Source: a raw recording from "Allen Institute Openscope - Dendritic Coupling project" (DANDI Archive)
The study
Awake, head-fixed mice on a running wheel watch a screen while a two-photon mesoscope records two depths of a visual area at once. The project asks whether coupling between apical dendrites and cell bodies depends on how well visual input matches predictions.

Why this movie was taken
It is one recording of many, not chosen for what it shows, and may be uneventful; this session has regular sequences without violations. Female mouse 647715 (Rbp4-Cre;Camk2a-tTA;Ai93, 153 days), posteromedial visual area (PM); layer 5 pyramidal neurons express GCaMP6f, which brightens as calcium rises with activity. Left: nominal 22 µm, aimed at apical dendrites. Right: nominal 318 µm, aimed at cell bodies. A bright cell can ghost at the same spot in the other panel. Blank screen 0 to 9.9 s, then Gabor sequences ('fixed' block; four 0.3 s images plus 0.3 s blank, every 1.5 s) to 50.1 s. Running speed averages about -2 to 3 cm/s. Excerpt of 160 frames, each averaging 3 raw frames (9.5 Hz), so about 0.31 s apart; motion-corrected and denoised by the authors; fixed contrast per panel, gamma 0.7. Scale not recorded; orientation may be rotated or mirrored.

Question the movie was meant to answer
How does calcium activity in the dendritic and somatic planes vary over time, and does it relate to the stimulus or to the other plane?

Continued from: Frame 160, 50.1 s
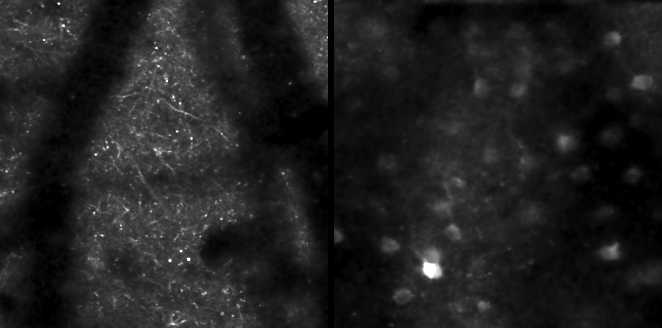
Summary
Layer 5 pyramidal neurons in PM have somata in the deeper plane and apical tufts near the pia. In other work, somata sum mostly feedforward input, tufts receive much of the feedback, and spikes link the two. GCaMP6f reports the resulting calcium.

Here, single neurons burst irregularly from the blank screen onward (0.6 to 9.8 s), so activity did not need Gabors. The process-bearing cell was already bright at 9.8 s, too early for a response to the first image, and a similar burst began before a sequence at 33.7 s. Smaller ones, shared with a left-edge cell, came at 17.3, 21.8 and 26.5 s. Staggered groups formed around 13.6, 22.7, 30.6, 36.3, 40.7 and 47.9 s, then broke up, consistent with shared input, a change of state or chance. The lower cell of the close pair burst most often, including at 27.1 to 32.2 s and again at 49.8 s. Tuft branches brightened briefly, sometimes singly (10.1, 15.4 s) and sometimes many together (25.5, 47.9 to 48.2 s), usually without a bright soma at the matching position.

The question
Partly answered. Calcium clearly varies over time: somatic bursts rise within a frame or two and mostly fade over about a second, in changing sets of cells, while tuft signals are brief. The stimulus relationship is unproven: activity precedes the Gabors, no cell responds to every sequence, and pooled burst starts show no significant preference for a sequence phase. The lower cell of the pair, silent on the blank, often starts 0.4 to 0.9 s in, but it skips sequences, fires off-phase (40.0 s), and its bias would not survive correction for the 33 cells compared. The two planes are related as populations: more tuft area is active when more somata start bursts (correlation about 0.4 to 0.5, strongest at zero lag, with ghost sites excluded; about 0.15 expected by chance). A second mouse shows a weaker relation, and area AM of this mouse none that is clear. Shared input, state or slight brain movement could produce it. Coupling within one cell is not shown. The best candidate rises in step with its soma at 24.9 to 25.2 s, but the branch stays dark when that soma bursts at 0.6 and 32.5 s. That need not exclude shared parentage, since in V1 about 40% of layer 5 somatic events fade before the tuft [PMC6974354]. Patches over bright somata recur at nearly the same small offset and are probably ghosts.

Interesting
1. The close pair mostly takes turns: the lower cell bursts at 32.2 s, the upper at 33.1 s, yet both are bright at 47.9 s. They may receive largely different inputs, with inhibition as another possibility. I am confident that they can fire separately, but not why; longer recordings with cross-correlation, then paired patching, would test this.

2. The same bottom tuft segments flash with the upper cell at 32.8 and 47.9 s, but not during its burst at 46.0 s, and tuft branches lose calcium faster than most somata (40.7 to 41.0 s; 48.5 to 48.9 s). Some bursts may reach the tuft and others not, or the parents differ. I am fairly sure the signals are dendritic, but unsure whose they are. Sparse labelling, tracing branches to their somata and faster imaging would tell.

3. The process-bearing cell's four bursts during the Gabors (17.3, 21.8, 26.5, 33.7 s) all start around the blank gap. This could reflect anticipation, a delayed response to the last Gabor, or chance. My confidence is low. Many repeats, omitted or jittered sequences and matched blank periods, with running and pupil recorded, would separate these.

